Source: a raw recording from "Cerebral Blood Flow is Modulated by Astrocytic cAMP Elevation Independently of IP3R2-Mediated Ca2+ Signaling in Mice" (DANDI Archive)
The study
Astrocytes wrap the brain's blood vessels. The authors ask whether raising astrocyte cAMP changes vessel diameter, and whether this needs calcium release through IP3 receptor type 2 (IP3R2). bPAC, a bacterial enzyme that makes cAMP under blue light, is expressed in mouse cortical astrocytes by AAV. IP3R2 knockouts, startle and whisker stimulation serve as comparisons.

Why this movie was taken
It is one of many recordings of wild-type and knockout mice given light pulses; it was not chosen for what it shows. An awake 18-week male IP3R2 wild-type mouse with bPAC in astrocytes is filmed over somatosensory cortex from above with a one-photon macroscope. Astrocytic Pink Flamindo brightens as cAMP rises; vessels are dark and single cells are not resolved. Left: fluorescence, fixed contrast. Right: smoothed brightness change from the first 18 s (mid-grey none, white brighter, black dimmer; limits ±17.6%). The clip runs 0 to 119.2 s in 150 frames, about 0.8 s apart, each averaging 4 raw frames. Blue light is on from 18.9 to 19.9 s; the even flash then is light leaking into the camera. Blood volume, movement and bleaching also alter brightness; motion and bleaching are uncorrected. Scale not recorded.

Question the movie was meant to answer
Do tissue fluorescence and the vessels change after the blue-light pulse, and if so when, where and in which direction?

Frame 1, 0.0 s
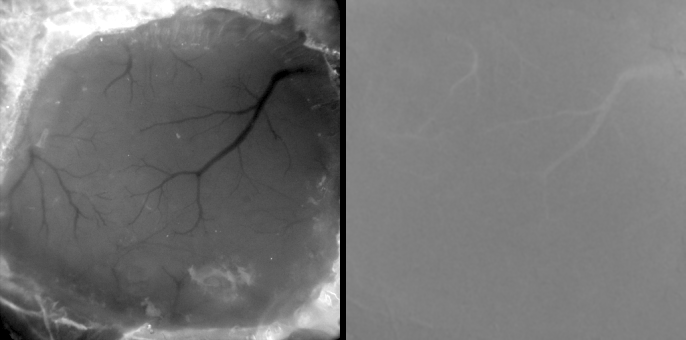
The astrocytes of this awake mouse's somatosensory cortex are at rest before the light pulse, and Pink Flamindo gives a nearly uniform map across the tissue, with no local patch of raised cAMP. Astrocytes tile the cortex and press endfeet against penetrating arterioles and capillaries, where they can influence the smooth muscle and pericytes that set vessel diameter. Blue light will make bPAC convert ATP to cAMP inside them. This animal retains IP3R2, the main route for calcium release from the astrocyte endoplasmic reticulum, so any effect of cAMP that depends on that release remains possible here.

Haemoglobin absorbs light, so blood outlines the branching surface vessels. The broad trunk collecting many tapering branches is probably a vein, though flow direction is not visible. Several vessels, including this trunk, are slightly brighter than their own average over the first 18 s. They probably hold a little less blood now, through a narrower calibre or lower haemoglobin content; slight tissue movement could contribute. Such drift is expected in an awake animal, whose arousal and vasomotion continually alter blood volume. Vessel brightness therefore already varies without stimulation, and a response to light must exceed this variation.

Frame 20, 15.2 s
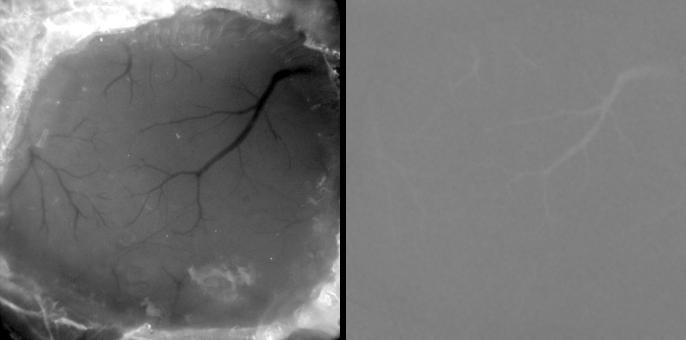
Before any blue light, the cortical vessels fluctuate around their baseline while the astrocytes' cAMP signal stays nearly flat. The large trunk and its branches darken near 3 s, lighten at 4.8 s, darken again near 7, 10.4 and 12.8 s, then lighten by 15.2 s, so what I called drift at 0.0 s is better read as a reversible fluctuation. These swings span about 2% relative to the nearby cortex. The vessels change together, along their whole length and across their whole width, which favours a shared change in blood content over sideways movement.

The bone rim and cortex do shift together very slightly at 13.6 s, so the mouse probably moved just before the second lightening. In other work, movement quickly lowers the haemoglobin content of large cortical draining veins (PMC11931294), which fits if the trunk is a vein. Arteriolar vasomotion and arousal-linked noradrenergic drive are alternatives. Pink Flamindo shows no local or sustained rise between vessels, so nothing here points to astrocytic cAMP as the driver. A light-evoked vessel response must outlast or exceed these swings.

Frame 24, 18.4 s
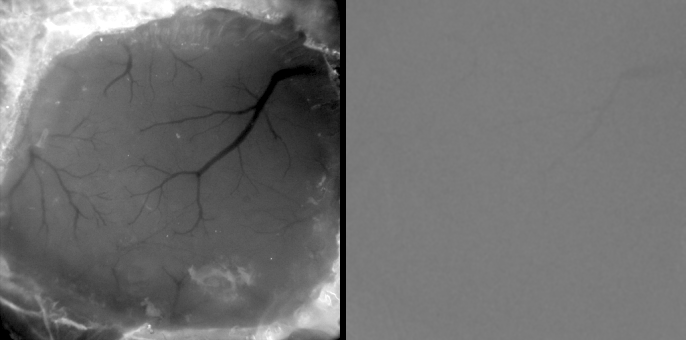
The cortical vessels complete another spontaneous swing just before the blue light. The trunk and its branches pass from slightly lighter than baseline at 15.2 s, through near baseline at 16.0 s, to darkest around 17.6 s, and are already recovering at 18.4 s. They are probably holding slightly more blood or haemoglobin, then starting to lose it again. The light phases at 4.8 and 15.2 s lie about 10 s apart, close to the roughly 0.1 Hz vasomotion known in awake mouse cortex, though so few irregular swings cannot establish a rhythm.

The tissue between vessels also dims very slightly and almost evenly. Greater blood volume in unresolved capillaries or bleaching could do this, so it need not mean that astrocytic cAMP has fallen; Pink Flamindo shows no local rise. The pulse will therefore reach vessels that are slightly blood-filled and already lightening, so a brief further lightening afterwards would not by itself show a bPAC effect.

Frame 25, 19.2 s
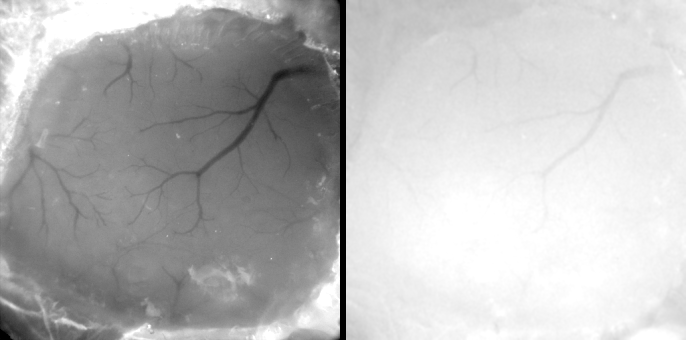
The blue light is now reaching the cortex, so bPAC in the astrocytes is probably starting to make cAMP, but this frame cannot show it. Brightness jumps within one frame across the whole window, including the bone and tissue at its rim. Light leaking into the camera explains that, whereas cAMP would be expected to build up over seconds in astrocytes expressing bPAC.

The large trunk and its branches brighten less than the cortex around them. Haemoglobin absorbs blue light strongly, so blood probably returns less of the flash; the contrast does not show that the vessels have dilated. The gain is greatest in the cortex beyond the trunk's fork, where the map reaches its upper limit. Light delivery may be strongest there, and bPAC activation with it, but uneven leak or reflection could look the same. A real Pink Flamindo or vessel response must be judged after the light goes off.

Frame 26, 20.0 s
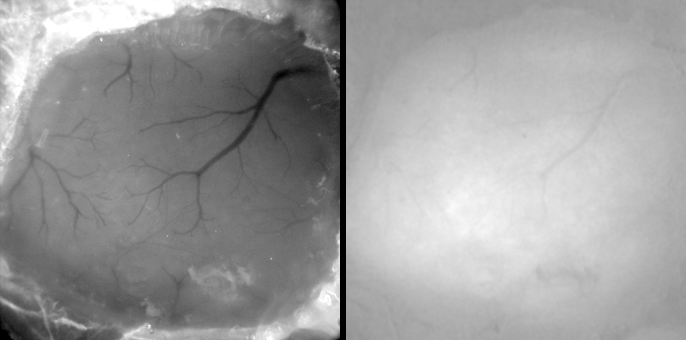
The cortex stays brighter as the flash fades, so part of this rise may be astrocytic Pink Flamindo reporting new cAMP made by bPAC. The rim has fallen most of the way back towards baseline, while the tissue inside the window stays well above it, most strongly between the trunk's fork and the neighbouring vessel tree. The opaque patch near the window's edge gains less than the cortex around it. That fits a signal from labelled tissue better than uniform leak alone, and suggests the stronger gain at 19.2 s was not all leak.

The timing is still ambiguous. Some leak may remain in this average. Blue light alone can photoactivate mApple-based sensors: R-GECO1 does so for about a second (PMC3586699). Pink Flamindo, however, changed little without bPAC in cultured cells (PMC5544736), so this is probably a small part. A cAMP rise should persist or build over the following seconds.

The trunk gains less than the tissue because blood masks fluorescence; its calibre has not visibly changed, so there is no clear vascular response yet.

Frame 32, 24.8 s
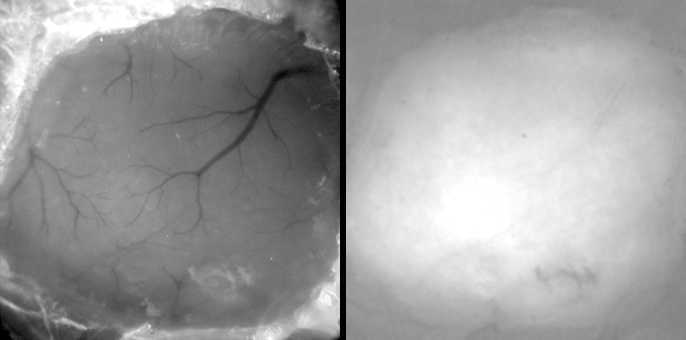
The astrocytes are now probably holding and still slightly adding to their raised cAMP. Pink Flamindo dips at 20.8 s as the last leak clears, but most of the rise is already present; it then gains a few more points by 24.8 s, almost 5 s after the light went off, while the rim stays near baseline. Leak or sensor photoactivation should fade rather than build. In neurons, a bPAC-driven cAMP current took about 10 s to halve (PMC8522238), so synthesis probably still matches or outpaces phosphodiesterases. The rise spans the window but peaks between the trunk's fork and the neighbouring tree, where light or bPAC expression may be strongest; the map saturates there. Arousal is a weaker alternative, since a startling air puff raised no detectable astrocytic cAMP in mice (PMC6981284).

The whole window, rim included, shifts slightly between about 19 and 24 s, so the mouse probably moved. Over 20.8 to 22.4 s the upper trunk is slightly pale, as after the movement at 13.6 s, although the shift itself adds paired edges. This paling offsets the masking by blood that made the trunk gain less at 20.0 s. By 24.8 s it is fading and the lower trunk may be starting to widen, too little to call a response yet.

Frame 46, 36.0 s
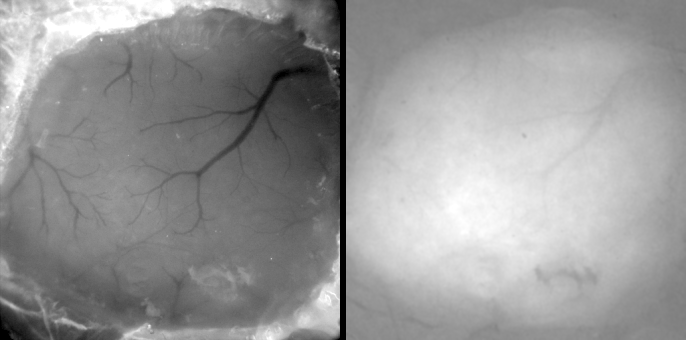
The cortical vessels now make their largest change so far, on top of the raised astrocytic cAMP signal. From 25.6 to 28.8 s the trunk, its branches and the neighbouring tree darken together across their full width, to about twice the deepest spontaneous darkening once masking by the brighter tissue is allowed for. The lower trunk is about 3 to 4% wider than at rest from 24.8 to 28.0 s, more than any swing before the light. This suggests a brief gain in blood with slight dilation.

Astrocytic cAMP could have relaxed the arterioles, but the darkening also follows the mouse's movement at 19 to 24 s, and movement or arousal commonly raises cortical blood volume. The vessels pale again by 29.6 to 30.4 s. From 31.2 s they settle moderately dark without clear widening. Much of that steady contrast is probably masking, because blood hides part of the brighter astrocytes.

Pink Flamindo stays near its peak from 24.8 to about 32 s, apart from a slight dip while the vessels are darkest, then declines by 36.0 s. Phosphodiesterases probably begin to outpace synthesis as bPAC switches off; bleaching could contribute.

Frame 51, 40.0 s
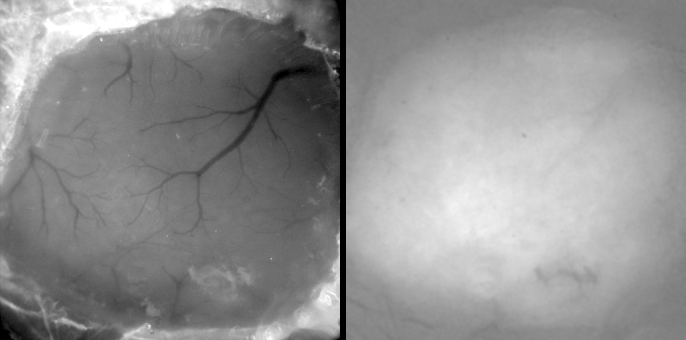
The astrocytes probably continue clearing the extra cAMP, slowly: Pink Flamindo eases down across the cortex between 36.0 and 40.0 s but remains well above its level before the light. The region between the trunk's fork and the neighbouring tree is still the brightest and is now below the map's upper limit, so its decline is easier to follow. Phosphodiesterases probably now outpace what synthesis remains, although uncorrected bleaching could add to the fall.

Blood explains this decline poorly. The trunk and the neighbouring tree darken together at 37.6 s, largely recover by 38.4 s, and the trunk almost blends into the cortex by 40.0 s. The resolved vessels therefore seem to hold no more blood than at 36.0 s, yet the tissue is dimmer; unresolved capillaries could still differ. The moderate darkness held since 31.2 s is thus easing as the tissue signal falls. The trunk is only about 1% wider than at rest, within its spontaneous range, so this favours masking by blood with small swings on top over sustained bPAC-driven dilation.

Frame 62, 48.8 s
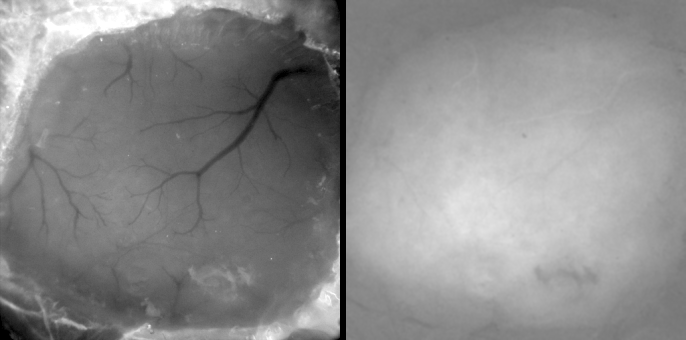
The astrocytes probably keep clearing cAMP, while vessel fluctuations ride on top. Pink Flamindo brightens briefly at 41.6 s, then falls to clearly below its 40.0 s level by 48.8 s. It still stands above baseline, most strongly between the trunk's fork and the neighbouring tree. The fall probably reflects phosphodiesterase activity outpacing synthesis, with uncorrected bleaching a possible contributor.

The trunk and its branches darken at 42.4 to 43.2 s as the tissue dims, so extra blood could explain that early step. The mouse then probably moves: rim and cortex shift together at 45.6 to 47.2 s, and by 47.2 s the trunk and its side branch are paler than the cortex. Paling after movement was also seen at 15.2 s, and fits a brief loss of haemoglobin from a large vein. Yet the tissue is dimmer still, so blood in the resolved vessels cannot explain the whole decline, although capillaries may differ.

At 48.8 s the upper trunk and a side branch carry thin pale lines, while vessels near the fork and in the neighbouring tree look slightly dark. A small position shift left by the movement could give this mixture. These quick reversals do not suggest a sustained bPAC-driven diameter change.

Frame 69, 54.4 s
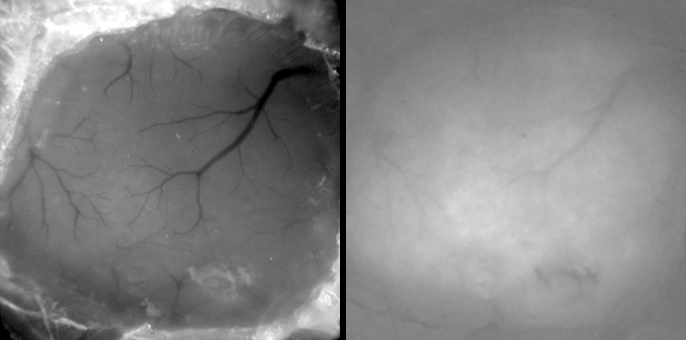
The cortical vessels go through two quick swings in blood content while the astrocytes' raised cAMP signal pauses in its decline, then drops. The mixed pale and dark pattern of 48.8 s persists faintly at 49.6 s. The trunk then darkens from 50.4 s, most broadly at 51.2 s when the neighbouring tree joins it, almost blends into the cortex by 52.8 s, and darkens again by 54.4 s. It darkens across its width without a clear pale edge, which suits more blood or haemoglobin better than sideways movement, though focus shifts could contribute. Two darkenings about 3 s apart are faster than 0.1 Hz vasomotion but as close as some dark phases before the light, so they need no cAMP; arousal or breathing-related venous pressure may be involved. No lasting widening is visible, so sustained bPAC-driven dilation remains unproven.

Pink Flamindo holds nearly level from 48.8 to 53.6 s, then falls by almost 2 percentage points in a single step at 54.4 s, as the vessels darken and the rim dims slightly. So abrupt a step is too fast for phosphodiesterases alone and probably includes more blood in unresolved vessels. The signal stays above baseline, brightest near the trunk's fork.

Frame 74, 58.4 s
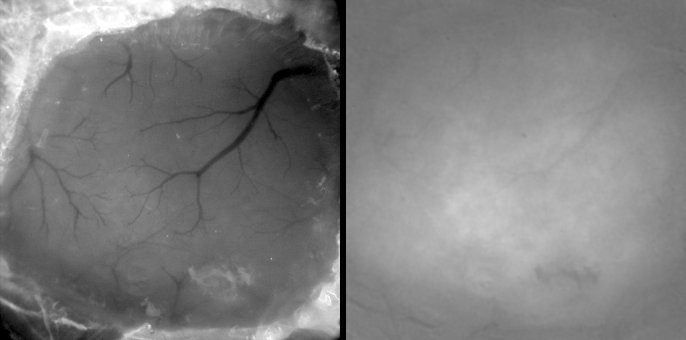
The astrocytes probably go on clearing cAMP, while the vessels make one more fast, reversible swing. The trunk almost blends into the cortex at 55.2 s, as the tissue briefly brightens. By 56.8 s the trunk, its branches and the neighbouring tree darken together while the tissue dims, and the vessels have largely faded back by 57.6 s. That pairing suggests a brief rise in blood content, though a small focus shift could contribute.

Darkenings at 51.2, 54.4 and 56.8 s are only 2 to 3 s apart, quick for smooth-muscle tone driven by astrocytes. Dark phases near 7, 10.4 and 12.8 s, before any light, were just as close, so this pace belongs to the resting vessels. Arousal or venous pressure changes fit, and sampling every 0.8 s could disguise still faster breathing. No lasting calibre change is visible.

At 58.4 s the trunk is paler than at 54.4 s, yet Pink Flamindo is lower across the cortex, so blood in resolved vessels again cannot explain the decline. The signal remains raised, mainly between the fork and the neighbouring tree; phosphodiesterases, with possible bleaching, probably account for the slow fall.

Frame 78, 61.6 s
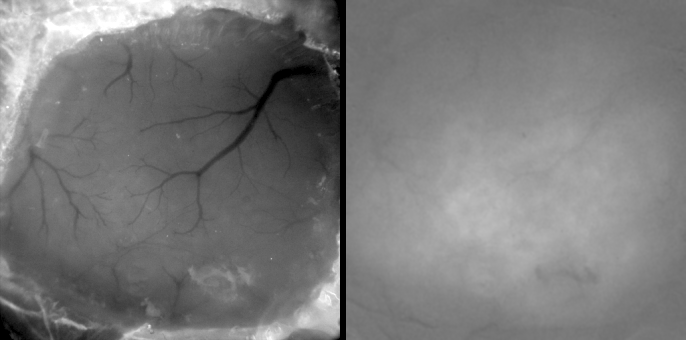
The cortical vessels settle for about two seconds while the astrocytes probably continue to clear cAMP. The trunk is faintly dark at 58.4 s, almost blends into the cortex from 59.2 to 60.8 s, and turns faintly dark again with the neighbouring tree by 61.6 s. The run of darkenings every 2 to 3 s therefore weakens here, which suits passing arousal or movement better than a regular oscillator. No lasting calibre change is visible.

Pink Flamindo edges down even while the trunk stays nearly neutral, so blood in the resolved vessels again explains the fall poorly; the extra dimming at 61.6 s may include some blood. The cortex beside the upper trunk now looks close to baseline, whereas the area between the fork and the neighbouring tree remains raised. Astrocytes there probably made the most cAMP and so take longer to clear it, although bleaching could bring the weaker areas to baseline before cAMP itself has fully recovered.

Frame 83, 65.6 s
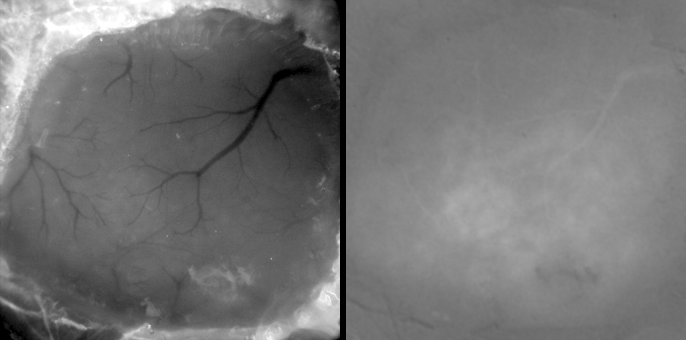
The cortical vessels reverse from slightly dark to pale as the mouse probably moves, while the tissue between them dims faster than slow cAMP clearance alone would predict. The trunk nearly blends into the cortex at 62.4 and 63.2 s and is faintly dark at 64.0 s. At 64.8 s the rim and cortex shift together and the trunk shows thin pale and dark lines, which the shift explains; by 65.6 s it is pale along much of its length with several branches.

This is the third clear paling to follow a movement after a pause, as at 15.2 and 47.2 s, so movement or the arousal with it is the likeliest trigger. Less blood in the trunk could make it pale, but its calibre has not clearly changed. If it is a vein, more oxygenated blood passing through could also lighten it, while extra blood in unresolved capillaries dims the tissue.

Pink Flamindo falls little until 64.0 s, so the later drop is probably partly haemodynamic, over continuing cAMP breakdown or bleaching. It remains raised between the fork and the neighbouring tree and beyond the fork. Pale vessels this brief are not evidence of a bPAC-driven constriction.

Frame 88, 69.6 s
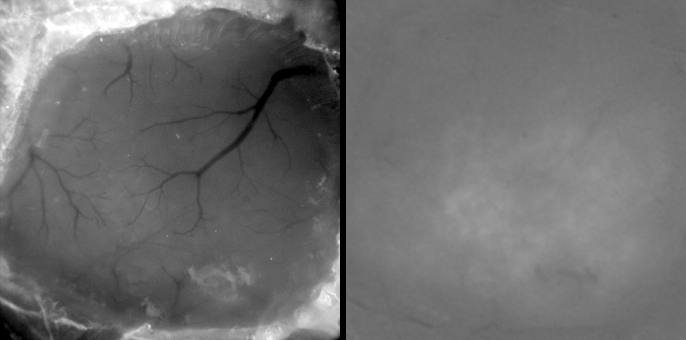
The cortical vessels swing from pale to dark in about 2.4 s, while astrocytic cAMP probably keeps falling underneath. The trunk and its side branches are palest at 66.4 s, blend into the cortex at 67.2 s, darken together with the neighbouring tree by 68.8 s, then largely fade back by 69.6 s. This shared, full-width reversal suits a brief loss and regain of blood or haemoglobin, probably from arousal or body movement, and shows no lasting calibre change. The tissue brightens slightly as the trunk pales further at 66.4 s, which weakens my 65.6 s suggestion that capillaries were filling meanwhile.

Pink Flamindo is lower at 69.6 s than at 68.8 s although the trunk is less dark, so continuing cAMP breakdown, bleaching or lagging capillary blood must contribute. The peak near the fork is fading into a broader, weak rise. Cortex beside the upper trunk looks at or slightly below baseline, more likely through bleaching or blood than cAMP below rest.

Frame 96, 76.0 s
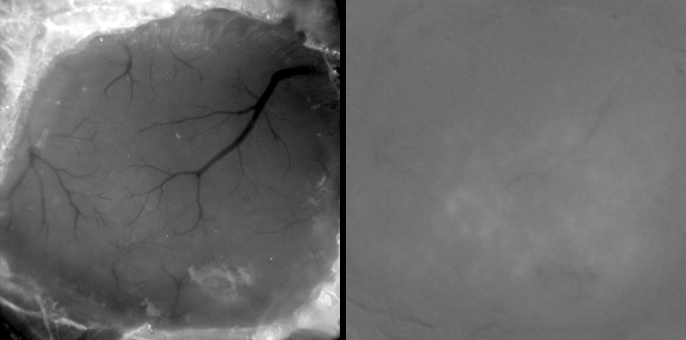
The astrocytes have probably cleared most of the extra cAMP about 56 s after the light went off. Pink Flamindo falls unevenly: it brightens slightly at 70.4 s, drops by 72.0 s, recovers a little at 72.8 s, then declines to a lower level by 76.0 s. What remains is a mottled rise of about 2% over the rest of the cortex, between the trunk's fork and the neighbouring tree and, just as strongly, across a broader area beyond the fork. Astrocytes there probably made the most cAMP, though uneven bPAC or sensor expression would also leave patches.

Much of the remaining cortex now looks slightly below its level before the light. Bleaching probably contributes, so the sensor's return to baseline cannot be timed exactly.

The trunk nearly blends into the cortex from 70.4 to 75.2 s and is faintly dark by 76.0 s. Most of the dimming precedes that darkening, so blood in the trunk explains little of it. The vessels are quieter than before, without lasting calibre change.

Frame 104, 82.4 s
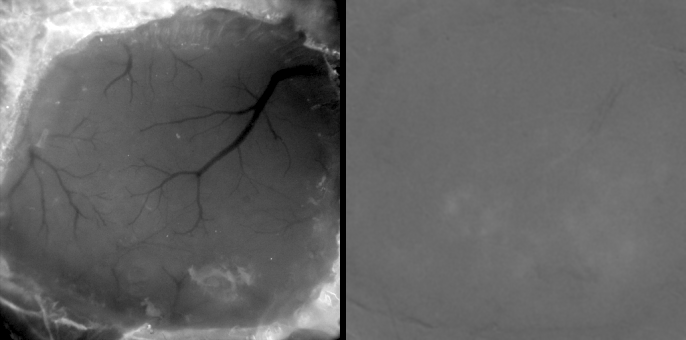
The astrocytes have probably cleared nearly all the extra cAMP about 62 s after the light went off. Pink Flamindo fades gradually from 76.0 to 82.4 s, leaving small mottled patches between the trunk's fork and the neighbouring tree and a similar faint rise beyond the fork, each only about 1% above the rest. Phosphodiesterases probably account for part of this last fall. Most of the cortex now sits about 3% below its level before the light. The slow downward drift already present before the pulse would account for about this much, so bleaching or lamp drift is likelier than cAMP below rest.

The vessels stop changing as one. Branches near the fork lose their faint darkening, while the upper trunk stays slightly dark from 79.2 s and shows paired dark lines by 81.6 to 82.4 s, when the trunk below turns faintly pale. Dark lines on both walls could mean slight local widening, but the opposite change downstream and no visible calibre change fit a small focus shift as well. A bPAC-driven dilation remains unproven.

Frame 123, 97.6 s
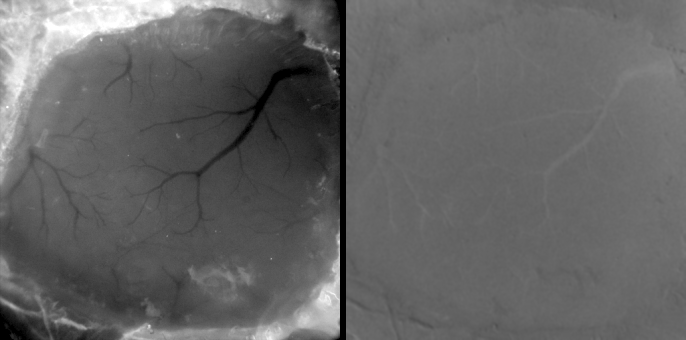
The vessels swing from pale to dark and back, while the last excess of astrocytic cAMP fades away. The trunk, its branches and the neighbouring tree all turn pale at 88.0 s, just after a small movement; the paleness lingers in the side branch at 89.6 s. By 91.2 s the trunk and the neighbouring tree have turned dark. The trunk's upper part stays dark along both walls until 94.4 s, so it may be slightly wider and hold more blood. This pale-then-dark sequence after movement resembles the one that followed the light at 20.8 to 28.8 s, yet occurs here without a pulse, which weakens the case that cAMP caused that earlier darkening.

The trunk lightens again at 95.2 s. Rim and cortex then shift together from 96.8 s, and paleness is widespread at 97.6 s. Less blood, or more oxygenated blood in a vein, could cause this; its reversals argue against bleaching.

The remaining Pink Flamindo patches near and beyond the fork shrink to traces by 89.6 s, are barely visible from 92.8 to 95.2 s, and are lost by 97.6 s, about 78 s after the light went off. Phosphodiesterases have probably cleared most of the cAMP, but bleaching could hide a small remainder.

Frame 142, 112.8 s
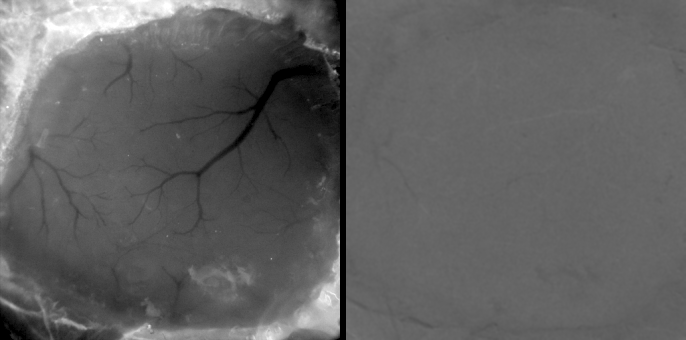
The vessels continue reversible swings that follow the mouse's movements, and the astrocytes' cAMP signal shows no local excess anywhere. The trunk's paleness grows to a peak at 98.4 s, as rim and cortex make their largest shift here, and fades by 100.8 s. The trunk turns slightly dark from 101.6 to 104.0 s, nearly vanishes at 105.6 s, pales at 108.0 s, is neutral at 110.4 s, then pales again at 111.2 s with another small shift. Paling soon after movement, with darkening a few seconds later, fits a brief haemoglobin loss from a large vein followed by refilling. Pale phases near 98, 108 and 111 s are too irregular for a 10 s rhythm.

The swings are less shared at times. The neighbouring tree is pale at 97.6 s but hardly joins in at 108.0 s, and at 112.8 s it is slightly dark while a side branch of the trunk is pale. Residual position shifts could add to this mixture.

Pink Flamindo wavers by about 1% with the vessels on a slow, even downward drift, more like bleaching than further cAMP clearance. No lasting vessel diameter change is visible.

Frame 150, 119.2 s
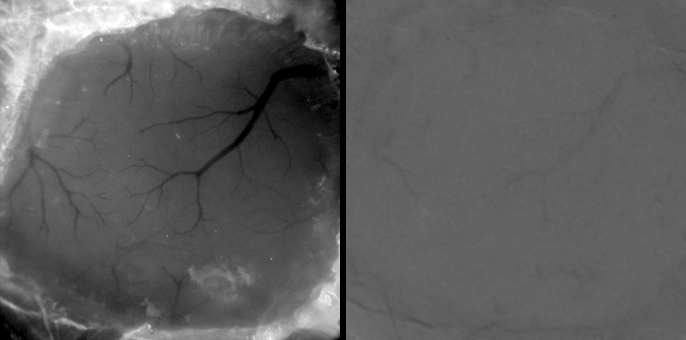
The cortical vessels make two more brief swings in blood content, while the astrocytes show no new cAMP signal. The trunk darkens from 113.6 s, most clearly at 115.2 s when its side branch turns from pale to dark, then nearly blends into the cortex by 118.4 s. It darkens again with that branch and the neighbouring tree at 119.2 s. These darkenings are about 4 s apart, as irregular as those before the light; the first follows the paling at 111.2 s and may be refilling, and arousal or focus change could add to either.

Pink Flamindo stays evenly about 4% below its starting level with no local excess, close to what the drift seen before the light would give, so bleaching probably hides whether cAMP has fully returned to rest. Across the recording, the clearest change after the light is in tissue fluorescence, probably astrocytic cAMP: a rapid rise, a plateau of several seconds and a fall over about a minute. The vessels also darkened strongly from 25.6 to 28.8 s, with the lower trunk 3 to 4% wider, but this was brief and followed movement. No sustained calibre change stands out from the spontaneous swings, although small diameter changes could escape this view.

